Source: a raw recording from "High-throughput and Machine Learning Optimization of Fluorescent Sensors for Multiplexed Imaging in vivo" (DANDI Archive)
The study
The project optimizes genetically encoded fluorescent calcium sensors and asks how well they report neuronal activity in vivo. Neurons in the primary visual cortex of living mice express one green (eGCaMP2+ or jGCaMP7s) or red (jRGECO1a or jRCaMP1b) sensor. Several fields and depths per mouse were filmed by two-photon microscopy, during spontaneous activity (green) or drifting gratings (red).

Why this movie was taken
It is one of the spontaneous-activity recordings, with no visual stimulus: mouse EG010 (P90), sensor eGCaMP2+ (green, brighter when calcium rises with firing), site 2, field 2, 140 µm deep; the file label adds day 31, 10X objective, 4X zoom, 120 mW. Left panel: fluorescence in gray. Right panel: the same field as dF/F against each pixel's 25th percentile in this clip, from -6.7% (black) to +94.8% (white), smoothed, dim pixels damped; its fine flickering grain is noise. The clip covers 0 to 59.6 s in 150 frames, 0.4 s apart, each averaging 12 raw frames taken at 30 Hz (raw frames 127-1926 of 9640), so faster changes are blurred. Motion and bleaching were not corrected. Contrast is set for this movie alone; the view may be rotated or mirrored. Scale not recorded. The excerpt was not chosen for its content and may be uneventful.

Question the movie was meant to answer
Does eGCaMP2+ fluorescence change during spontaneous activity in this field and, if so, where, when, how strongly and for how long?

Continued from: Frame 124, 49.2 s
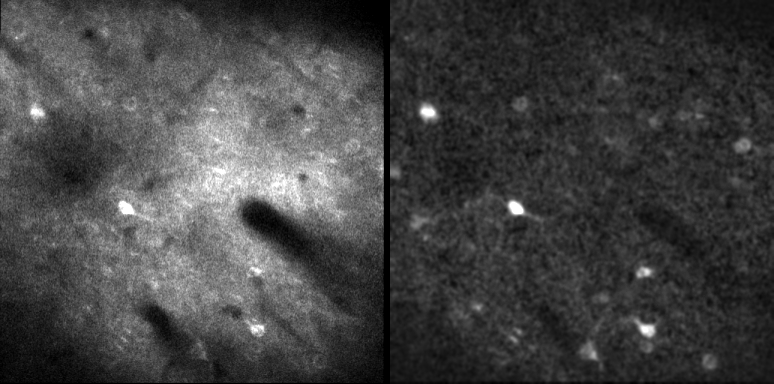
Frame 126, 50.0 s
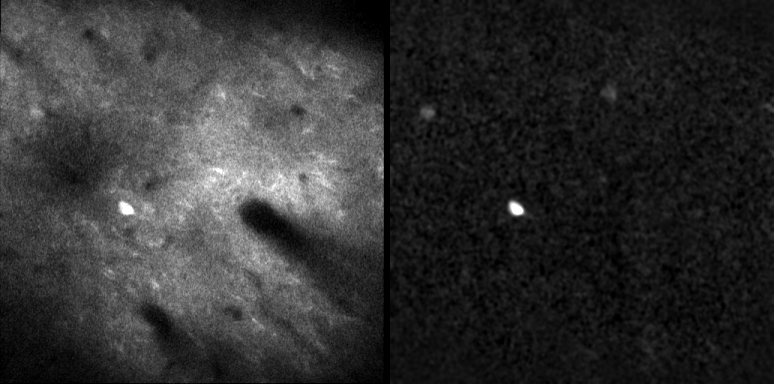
The shared burst narrows to one neuron as most of its participants stop firing and clear their calcium. The soma left of the large vessel strengthens at 49.6 s, its saturated area widening and its thin processes clearer, then stays at the display ceiling at 50.0 s while the field around it falls to baseline. It probably fired longer or took in more calcium than its neighbours, though saturation hides whether its own decline has begun.

The upper-left neuron fades stepwise to a faint patch, as expected for clearance. The two bright somata below the vessel weaken sharply by 49.6 s and are gone by 50.0 s. A soma above the large vessel joins weakly only at 49.6 s, so recruitment was staggered. The neuropil follows this spread: at 49.6 s it is still about 10% above baseline but has shifted from the lower to the upper tissue, and by 50.0 s it is near 1%.

The process toward the vessel persists for two frames, longer than most dendrites seen earlier, then almost vanishes while its soma stays bright. This again fits faster clearance from thin dendrites.

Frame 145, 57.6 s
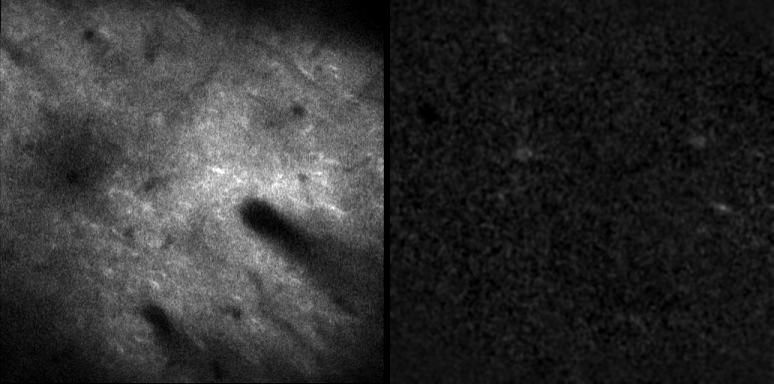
The cortex falls into long quiet stretches broken by weak, brief bouts. The soma left of the large vessel goes from the display ceiling to baseline between 50.0 and 51.2 s, as expected once firing stops and calcium is cleared. From 51.2 to 53.2 s almost nothing is raised. A soma lying above and to the left of the smaller vessel then becomes faintly active at 53.6 s and peaks at about half the display range at 54.0 s. The upper-left neuron and the neuropil, at about 4%, rise weakly with it. All are gone by 54.4 s, and the field stays quiet until 55.6 s.

At 56.0 s the angular cell near the lower edge and the neuropil rise for one frame. At 56.4 s several short, parallel neurites brighten beside the large vessel and below it, with only a faint soma above. They may be axons or dendrites of cells outside this plane. By 57.6 s they have faded; a different short neurite at the right and two other weak patches, probably somata, replace them.

The upper-left neuron is now darker than its own baseline. Its frequent firing probably lifted that 25th-percentile reference, so it was seldom fully at rest earlier.

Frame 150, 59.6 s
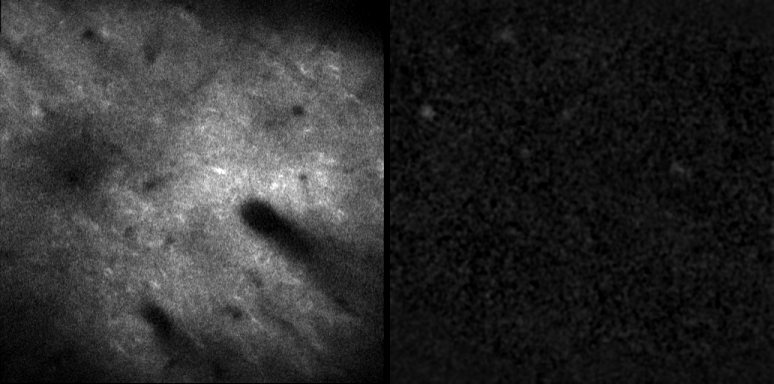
The cortex breaks its quiet with a short, staggered bout, then falls nearly silent again. At 58.0 s the upper-left neuron is still below its reference. By 58.4 s it and a neighbouring soma with a tapering process, probably a proximal dendrite, have gained calcium. At 58.8 s the upper-left neuron saturates, the neighbour holds its level and an elongated cell near the top edge joins, while the neuropil rises by about 6%. By 59.2 s the neighbour has faded and a soma above the large vessel peaks, so recruitment is sequential, perhaps through shared or recurrent input.

By 59.6 s only faint patches remain. The upper-left neuron falls stepwise, and two strong signals almost vanish within 0.4 s. Both are plausible for clearance, because cells fall to different extents and weaker loads clear sooner. Across the clip, eGCaMP2+ reports brief somatic transients, some exceeding about 95%. The neuropil usually rises when somata are active and falls within one or two frames. Averaging over 0.4 s and the display ceiling keep the exact decay uncertain.

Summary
Spikes admit calcium through voltage-gated channels, calcium binds eGCaMP2+ and brightens it, and clearance dims it again. In this unstimulated cortex, sparse firing and near silence alternate with short bouts in which several probable layer 2 somata brighten together or within about a second. The main bouts occur at 1.2–3.2, 16.0–17.6, 18.8–20.4, 21.6–22.8, 24.0–25.2, 28.4–32.8, 39.2–40.0, 44.8–45.2, 49.2–50.0 and 58.4–59.2 s. Quiet gaps include 14.4–15.2, 23.2–23.6, 38.0–38.8, 43.2–44.4 and 50.8–53.2 s. Different neurons usually lead, so shared or recurrent input probably combines with each cell's own drive. The upper-left neuron is the exception: it fires from 2.0 s to the end, often almost alone (6.0, 12.8, 34.4, 47.2 s). Its dendrites light up in the same places at most of its strong onsets and are mostly gone 0.4 s later while the soma stays bright, which suggests faster dendritic clearance. The neuropil rises by up to about 12%, usually when somata are active. Vessels hold their position and resting processes keep their contrast, so a focus shift is not needed to explain these changes, although a very small one cannot be excluded.

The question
The movie answers this largely. Yes, eGCaMP2+ fluorescence changes without a stimulus: the clearest changes are in scattered somata, for example at 6.0, 20.4, 24.0, 28.4–32.8, 47.2–48.8 and 49.2–50.0 s. Their strength runs from faint to beyond the 95% display limit, so true peaks are unknown. Somatic signals typically halve in about 0.4 s, close to the frame interval, and return to baseline in about a second; strong events such as 47.2 s outlast 1.6 s. The neuropil also changes: its median is near 0.5% when no cell is active and about 6% in strongly active frames, and about half of each rise is lost in 0.4 s. At 37.2 s it rises with few visible somata, so some of it probably comes from cells outside the plane. Saturation, 0.4 s averaging and the absence of electrical recording prevent measuring true peaks, spike number or the sensor's intrinsic decay.

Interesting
The upper-left neuron reaches the display ceiling in twelve bouts, sometimes with the group and sometimes nearly alone. It may be unusually excitable or strongly driven. Repetition is certain; the cause is not. Full-length, motion-corrected traces and targeted patch recording would test this.

Small sites brighten repeatedly in the same place when nearby somata are faint. A short segment left of the large vessel does so at 0.0 and 16.4–16.8 s, and a tiny site below that vessel at 18.4, 39.2 and 44.8 s. They could be neurites with local calcium events or axons from other cells. Confidence that they are real is moderate, and in their identity low. Fast volumetric imaging, or a calcium-insensitive red marker, would separate these.

Many active somata keep darker cores, probably nuclei excluding eGCaMP2+. In cultured cortical neurons, nuclear filling accompanies GCaMP overexpression and damage (PMC5904127), so these cells may still be healthy at day 31. I am moderately sure of exclusion, less of health. Nuclear staining and later imaging sessions would test both.

